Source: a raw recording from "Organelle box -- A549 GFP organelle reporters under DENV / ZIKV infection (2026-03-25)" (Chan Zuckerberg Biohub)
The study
Live A549 human lung adenocarcinoma cells, each well carrying one GFP-tagged organelle marker (NPM1, H2BC21, ACTB, SLC3A2 or G3BP1), were imaged in 3D by spinning-disk confocal every 6 h: two uninfected replicate wells, one with Dengue virus and one with Zika virus. The collection allows organelle markers to be compared across these conditions.

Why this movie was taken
It is one uninfected control field (well B5) among the G3BP1 fields; it was not chosen for any event. Left: GFP-tagged G3BP1, a stress granule marker, as the archive's maximum projection, which may not span the cells' full depth; gamma 0.7, fixed contrast, brightest parts may saturate. Right: label-free phase of the same field, one plane, reconstructed from brightfield. No virus was added here. Four frames only, at 0, 6, 12 and 18 h after the first; the exact start relative to infection of the other wells is not given (a few hours after virus addition). 0.353 µm per pixel. Cells can move, divide or detach unseen between frames. No correction for bleaching, drift or focus was added.

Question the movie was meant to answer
Without virus, how is G3BP1 distributed in the cells, and do its distribution or brightness, or the cells' number, shape and arrangement, change over 18 h?

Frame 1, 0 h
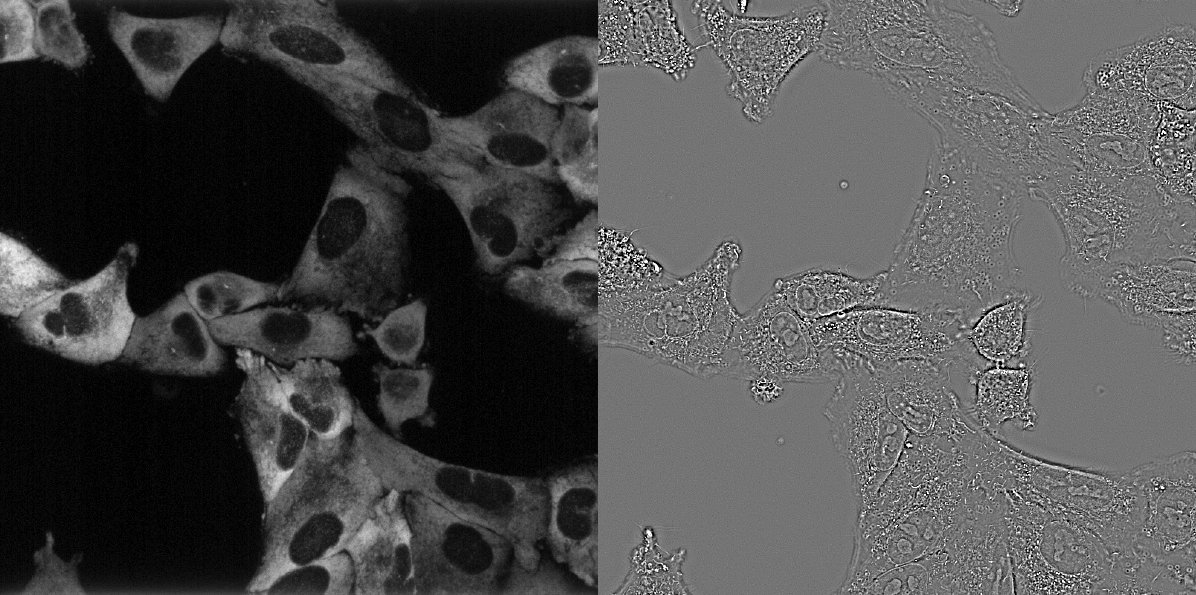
These A549 lung adenocarcinoma cells carry GFP-tagged G3BP1, an RNA-binding protein that reports on the state of translation. In growing cells most mRNA is on ribosomes and G3BP1 stays dispersed in the cytosol. Other work shows that when stress stalls translation initiation, often through eIF2α phosphorylation, the released mRNA binds G3BP1 dimers and condenses with them into stress granules within minutes to an hour. Dengue and Zika viruses are known to interfere with this response, so this virus-free well tests what G3BP1 and the cells do on their own over 18 h.

The cells now look unstressed by this measure: G3BP1 fills the cytoplasm almost evenly and is largely kept out of the nuclei, which stand out as dark ovals or lobed shapes. A few cells hold one or two tiny bright specks near the nucleus, too sparse for a typical stress granule response; their identity is unclear. G3BP1 signal differs several-fold between neighbours, probably from uneven expression and cell thickness, since this is a projection.

The cells are subconfluent, spread in connected strands around bare substrate, leaving room to migrate and divide. Two small, compact neighbours near the centre may be recent daughters, but no division was seen.

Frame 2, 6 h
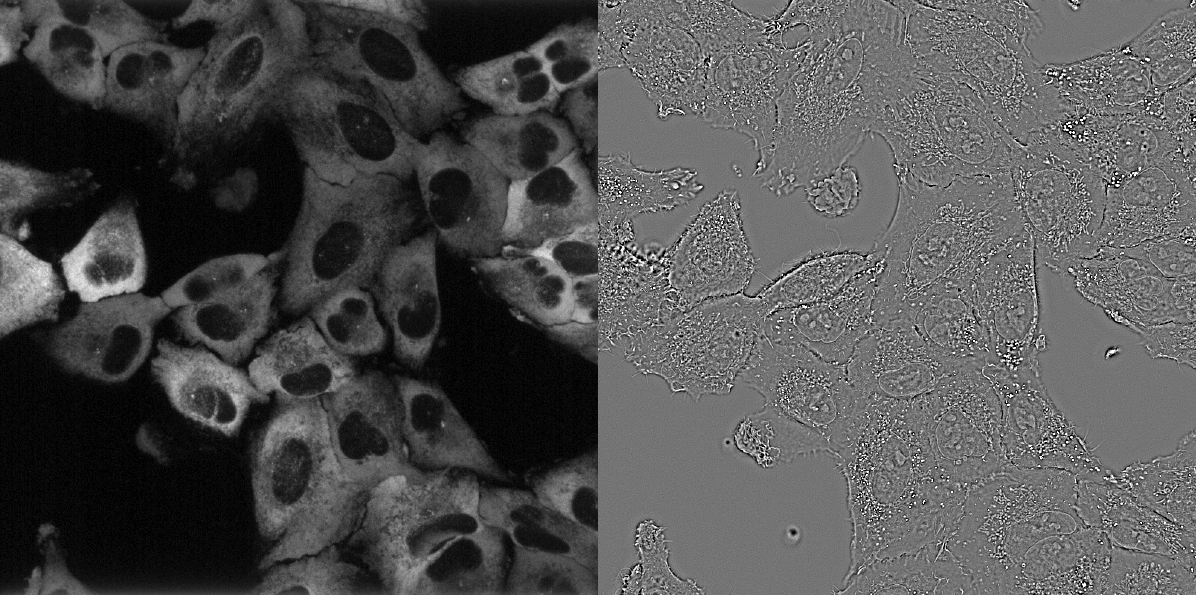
The cells are advancing over bare substrate while keeping G3BP1 dispersed, so translation shows no sign of a broad stall at this time point. Cell-free substrate has shrunk from roughly 36% to 17% of the field, and the upper and central strands have broadened into a more continuous sheet, with ruffled or tapered edges facing the remaining gaps. Migration, spreading and division could all contribute; no mitotic figure is clear, and cells may have entered from outside.

The bright cell with the cleft nucleus, probably the same one at left, has drawn into a narrower wedge as its neighbours shifted. The compact central pair is gone from its place; larger, flatter cells now lie there, perhaps the pair after spreading.

Two apparently re-identified cells still carry perinuclear specks, without evident growth, so these look more like stable small bodies than an expanding stress response. A rounded, G3BP1-dim body in the upper gap, about 18 µm across, shows no clear nucleus and appears tethered to the sheet by a thin strand. Its crinkled surface fits a ruffling cell margin or a detaching fragment; death is possible but not shown. A similar body lies at the lower edge of the sheet.

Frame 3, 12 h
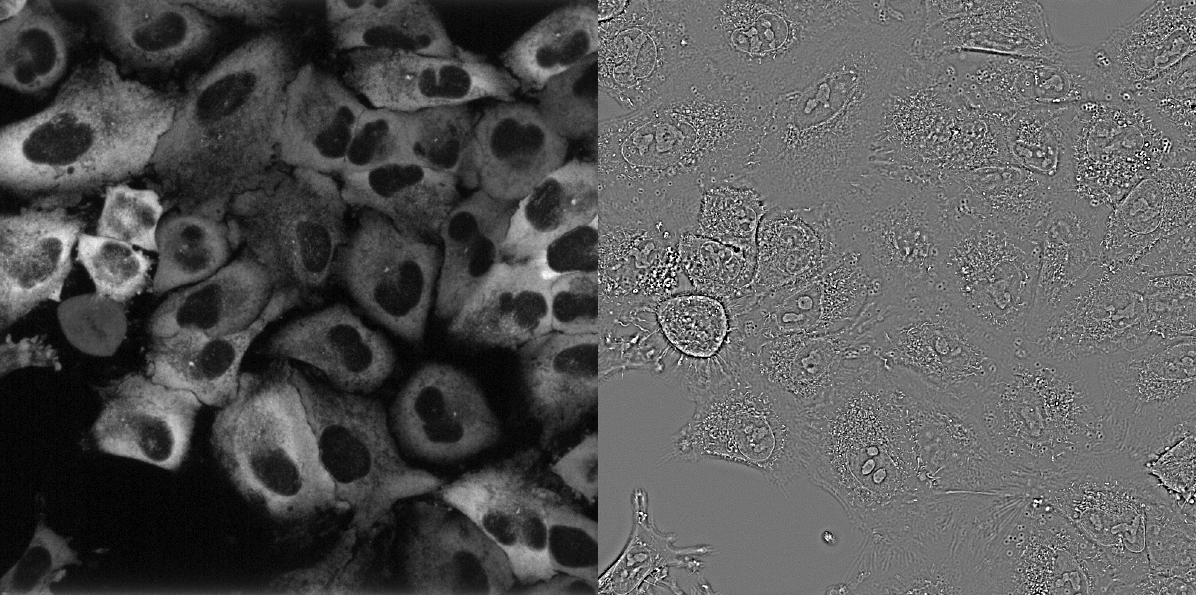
The culture is now proliferating as well as spreading. At the left edge of the sheet one cell has rounded up for mitosis: its G3BP1 fills the whole cell, since the nuclear envelope that excluded it has broken down, leaving only a narrow dark band, probably a metaphase plate seen edge-on. Phase shows fine retraction fibres still anchoring it to the substrate. It may be the dim cell that lay just below the bright wedge at 6 h, now missing from its place.

Where that wedge sat, two small, similarly bright cells lie side by side with nuclei excluding G3BP1, so it probably divided in the interval, each daughter inheriting its high G3BP1 level.

Neighbours have closed the upper gap, while bare substrate remains at lower left. The rounded, dim body there is gone, its fate unseen.

G3BP1 stays dispersed, even in the mitotic cell, with only sparse perinuclear specks, so growth proceeds without a visible stress granule response.

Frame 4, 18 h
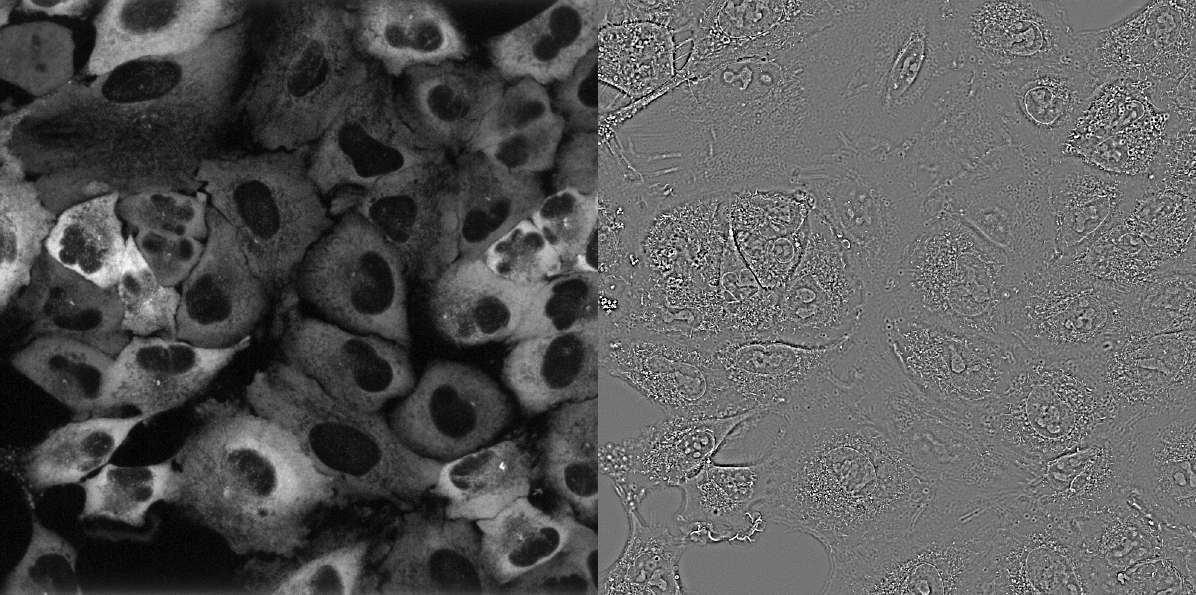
The sheet keeps growing, probably with several divisions in this interval, and its cells pack closer until only about 3% of the field is bare substrate. The mitotic cell's place is now covered by flat, dim interphase cells that exclude G3BP1 from their nuclei and may be its re-spread daughters. A compact, matching dim pair beside the bright pair lies where a single dim interphase cell was at 12 h, so it more likely came from that cell. The bright pair still touches; its upper member has spread.

The single cell at the lower left edge has probably divided: two similarly bright, smaller cells now meet there at a thin contact, one ruffling toward the open substrate. A matching bright pair at lower right, where one cell with a two-part nuclear outline lay, may be another division. At the top left, a compact cell with G3BP1 throughout, two faint dark spots in line and retraction fibres is probably in mitosis.

Many cells carry one or a few specks, often in a nuclear notch. That position suggests a centrosome-associated or aggregate body, a guess, rather than scattered stress granules. Across 18 h, G3BP1 stays dispersed with no clear overall brightness trend, a baseline for the infected wells.

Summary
These A549 cells, growing without virus, keep G3BP1 dispersed in the cytosol. This is expected when most mRNA is on ribosomes and little is free to condense with G3BP1 into stress granules. At 0 h the cells form strands around bare substrate, and G3BP1 fills their cytoplasm but is largely kept out of their nuclei. By 6 h the cells have broadened into a more continuous sheet, probably by migration, spreading and division together.

At 12 h one rounded cell with retraction fibres holds G3BP1 throughout, as expected once the nuclear envelope breaks down in mitosis. Two small bright cells are probably daughters of the bright wedge seen at 6 h. At 18 h these two still touch. A compact dim pair beside them and a pair at the lower left edge probably come from other divisions, a lower right pair may too, and a cell at the upper left is probably in mitosis. By then the sheet covers nearly all the substrate.

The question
The movie answers this partly. All four frames show dispersed cytoplasmic G3BP1, with only sparse specks, about one per cell on average at every time point, and no field-wide stress granule response. The same speck count in a Dengue field of this experiment rises about eightfold over the 18 h, so such a response would have been detected. Brightness differs several-fold between cells at every time point, without a clear common trend: the median over the cells falls by only about 10%. Fixed contrast and almost no saturation help that comparison, but cell thickness, projection and bleaching prevent a firm measurement.

The cell population does change: by rough count, cells in the field rise from the high twenties at 0 h to about forty at 18 h, and bare substrate falls from about 36% to 17%, 8% and 3% of the field. Migration across the field edges prevents a division rate. With 6 h gaps, brief granule episodes would be missed. Two fields from the other uninfected well also fill in while G3BP1 stays dispersed, but one field cannot represent this well.

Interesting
1. Many cells carry one or a few G3BP1 specks, often in a nuclear notch at 18 h, and one lower right cell has a particularly bright one. These could be centrosome-associated bodies, aggregates of the tagged protein or lysosomal material. The recurrence is fairly certain, the identity is not. Staining for pericentrin, LAMP1 and a second granule protein such as TIA1, plus cycloheximide treatment, would help separate these from stress granules.

2. G3BP1 brightness seems to pass to daughters: the bright wedge probably gave a bright pair of nearly the same level, and the lower left pair is within about 20% of its presumed parent. Heritable expression differences could alter granule thresholds cell by cell. Confidence is moderate, as lineages are inferred. Imaging every 10 minutes followed by arsenite would test both ideas.

3. Several nuclei are deeply lobed, and some cells at 18 h seem to have several nuclear compartments. This could reflect nuclear shape, chromosome missegregation or failed cytokinesis. The lobing is clear, the cause is not. A DNA and lamin label in 3D, with frequent imaging through mitosis, would distinguish these.

